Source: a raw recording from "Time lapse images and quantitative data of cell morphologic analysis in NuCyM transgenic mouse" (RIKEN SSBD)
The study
NuCyM is a genetically encoded morphology marker. Its mCherry labels both nuclei (histone H1) and plasma membranes (KRas CAAX); its cytoplasmic iRFP was not imaged here. The collection holds a mouse liver time-lapse and two cysts of NuCyM-expressing MDCK (dog kidney epithelial) cells.

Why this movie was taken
No reason is stated. It is one of the two living cysts, in 3D gel, two-photon, no treatment recorded. Left (grey) and right (magenta): mCherry. Right, green: summed cytoplasmic channels, inferred to be CFP and YFP of an ERK FRET sensor; green shows sensor location, not ERK activity. Five frames about 4.1 h apart: images at 0, 3 h 44 min and 16 h 25 min (frames 1, 2, 5); frames 3 and 4 are black, with no data. Each image is a smoothed mean of three mid-cyst planes 2 µm apart; panels are 73 µm wide. Visits 1 and 2 were rescaled and padded. Focus and laser power differed and visits are not registered, so shifts in position or overall brightness need not be biological. Cells cannot be tracked across gaps; that it is the same cyst is inferred from the position number.

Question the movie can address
How do the cyst's overall form and its cells' shapes and nuclei compare between visits?

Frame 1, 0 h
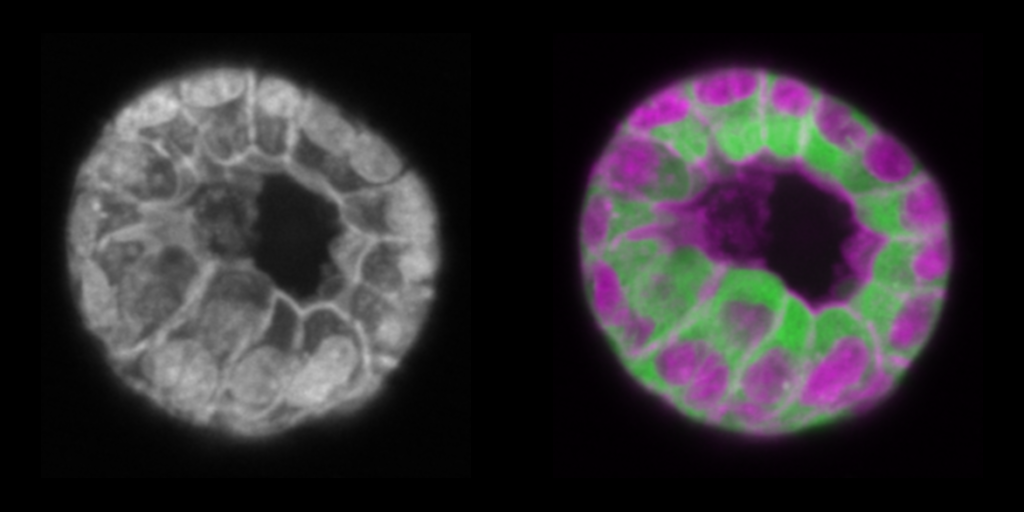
MDCK cells, grown from dog kidney tubule epithelium, have built a hollow cyst in gel: a closed, polarised layer whose basal faces meet the matrix and whose apical faces enclose a lumen. In MDCK cysts generally, tight junctions seal the cells together near the apex, while ion and water transport into the lumen builds pressure that cell tension resists. NuCyM's mCherry marks nuclei through histone H1 and plasma membranes through the CAAX anchor, and the inferred ERK sensor fills the cytoplasm. With no treatment recorded, the movie can compare cyst form, cell shape and nuclei between visits, but not ERK activity.

The cyst is already mature, roughly 53 µm across, with an open lumen. Most nuclei lie basally, leaving sensor-filled cytoplasm toward the lumen, as expected of polarised cells. Lateral membranes separate neighbours, and several apices dome inward, so junctional tension or crowding probably shapes them along with lumen pressure. The wall is uneven: about 12 to 14 µm tall on one side and up to about 24 µm opposite, where a few fainter nuclei sit above the basal row. Cells there either overlap or are cut obliquely. Part of the lumen holds textured mCherry with little sensor, probably apical membrane cut obliquely or shed membrane; the averaged planes cannot distinguish these. No condensed mitotic chromosomes are evident, so I see no clear division in this section.

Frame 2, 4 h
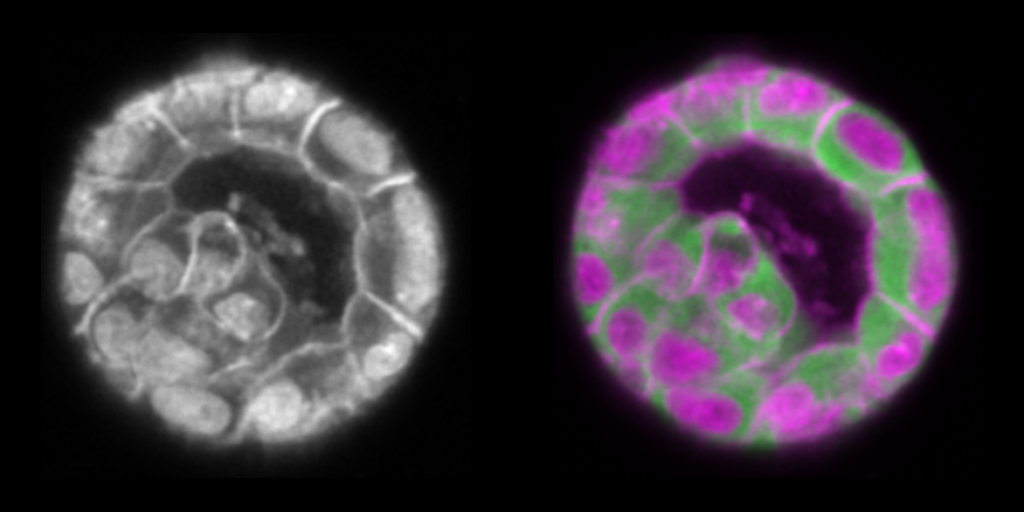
The cyst keeps its closed, polarised wall and is about 55 µm across, close to its earlier size, but this section now shows a more lopsided epithelium. On one side, cells crowd into a mound several nuclei deep, up to about 27 µm tall. It indents the lumen into a crescent without shrinking its cut area, which is about 340 µm² against 290 before. Some of these cells have rounded faces and nuclei well away from the matrix. Opposite, the cells are broad, with basal nuclei elongated along the wall and flatter apices than before. That side is still about 12 to 14 µm tall, so its cells look broader without being visibly squashed.

Misoriented division or crowding could have pushed cells inward. However, the mound lies on the same side as the taller wall with its inner nuclei, and the focus differs, so it may be that same region cut differently. Whole-cyst rotation, known from other epithelial spheroids in gel (mammary MCF10A; PMC10039078), could also bring a new section into view. The unthinned opposite wall gives no sign that lumen pressure flattened it. I see no division or completed extrusion.

Isolated mCherry fragments lacking sensor lie in the lumen. They favour shed membrane there, though out-of-plane folds remain possible, and they do not settle what the earlier patch was.

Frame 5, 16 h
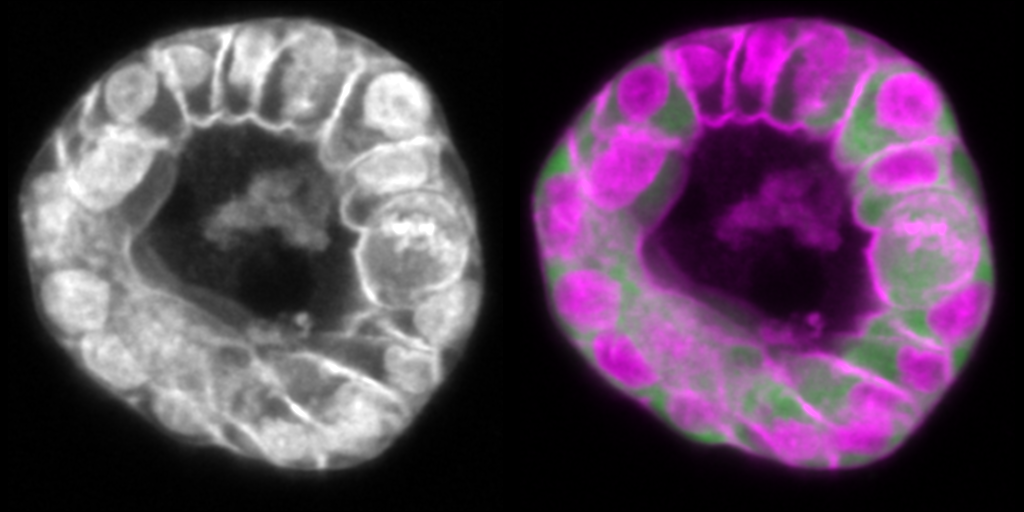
The cyst is still proliferating: a large rounded cell in the wall holds condensed H1-labelled chromatin in a bar about 7 µm long, probably a metaphase plate. Unbound H1 and sensor mix through the rest of this cell, as expected once the nuclear envelope breaks down. The plate runs from lumen toward matrix, so the spindle probably lies along the wall. Division that way would keep both daughters in the layer, as is usual in MDCK cysts (PMC8959941), but separation is not seen.

The cyst is about 65 µm across, and the lumen's cut area has doubled to nearly 700 µm², a fifth of the section against about an eighth before. Yet the wall has not thinned: it is now fairly even, about 13 to 20 µm tall all round. Added cells plus fluid secretion explain that better than pressure stretching a fixed set of cells. A different plane could also change the profile, and nuclear profiles are larger by a similar linear factor, so a rescaling error could account for part of the size gain, though not for the lumen's larger share. Some cells are now narrow and columnar, with scalloped apices and little sensor, which suggests crowding and uneven expression. The mound is absent here: rearrangement, extrusion or rotation out of section are all possible during the unseen 12.7 h. A larger sensor-poor mCherry mass lies in the lumen, probably accumulated shed membrane or cell remnants.

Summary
MDCK cells form a cyst by polarising around a shared lumen, with basal faces on the gel and apical faces inward. From other work, junctions seal the layer, ion-driven fluid secretion pressurises the lumen, and division along the wall adds cells without stacking them (PMC8959941).

At 0 h the cyst was already mature, about 53 µm across, with mostly basal nuclei, and taller cells on one side where a few nuclei lay above the basal row. At 3 h 44 min it was about 55 µm across. On that same side the section held a mound several nuclei deep, indenting the lumen into a crescent of similar area, while cells opposite were broad but no lower than before. At 16 h 25 min it was about 65 µm across, with a lumen twice the cut area, a more even wall that had not thinned, some narrow columnar cells, no mound, and one rounded cell with a probable metaphase plate. Sensor-poor mCherry lay over the lumen at every visit, though at 0 h it may be apical membrane cut obliquely. The wall stayed closed in these sections, so the epithelium kept its architecture while its cells probably grew, divided and rearranged. How it did so fell largely between visits.

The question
The movie answers partly. Frames 1, 2 and 5 clearly show a closed, single-lumen cyst with mostly basal nuclei. Its size was similar at the first two visits and larger in frame 5. Growth is likely, but the nuclear profiles are larger by about the same factor, and the collection's other cyst also enlarges between these visits, so uncertain rescaling could contribute. The lumen's rise from about 13% to 20% of the section does not depend on scale, only on plane. Cell shape varied more around the wall than consistently over time: tall and low cells in frame 1, mounded and broad cells in frame 2, and columnar, domed and mitotic cells in frame 5. Nuclei were elongated along the wall in broad cells and rounder elsewhere. Without tracking, full volumes or frames 3 and 4, individual cells' changes and their rates cannot be determined.

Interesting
1. The mitotic cell at 16 h 25 min has its plate running from lumen to matrix, but about 5 µm from one lateral side and 11 µm from the other. The spindle probably lies along the wall; the offset could mean spindle movement, unequal division or an oblique cut. In HeLa cells plates are often off-centre in the spindle early and centre before anaphase (PMC4536468), so unequal division need not follow. I am fairly sure of metaphase, unsure of the offset. Imaging full volumes every few minutes with a tubulin marker would test it.

2. The mound at 3 h 44 min could be misoriented daughters, crowding before extrusion, or a tall wall cut obliquely. It lies on the side that was already tall, with inner nuclei, at 0 h, which favours one persistent region over a new event. My confidence that cells truly stacked is low to moderate. Tracking nuclei in 3D, with apical podocalyxin and caspase markers, would separate these.

3. Sensor-poor mCherry material lies in the lumen and looks larger at 16 h 25 min, about 155 µm² in section against small fragments at 3 h 44 min. It is probably shed membrane or cell remnants; accumulation is uncertain because planes differ. In another study most control MDCK cysts had debris-free lumens, while cysts with faulty divisions held apoptotic remnants (PMC4303893). Whole-lumen imaging with DNA, annexin V and apical membrane markers, with and without caspase inhibition, would identify its source.

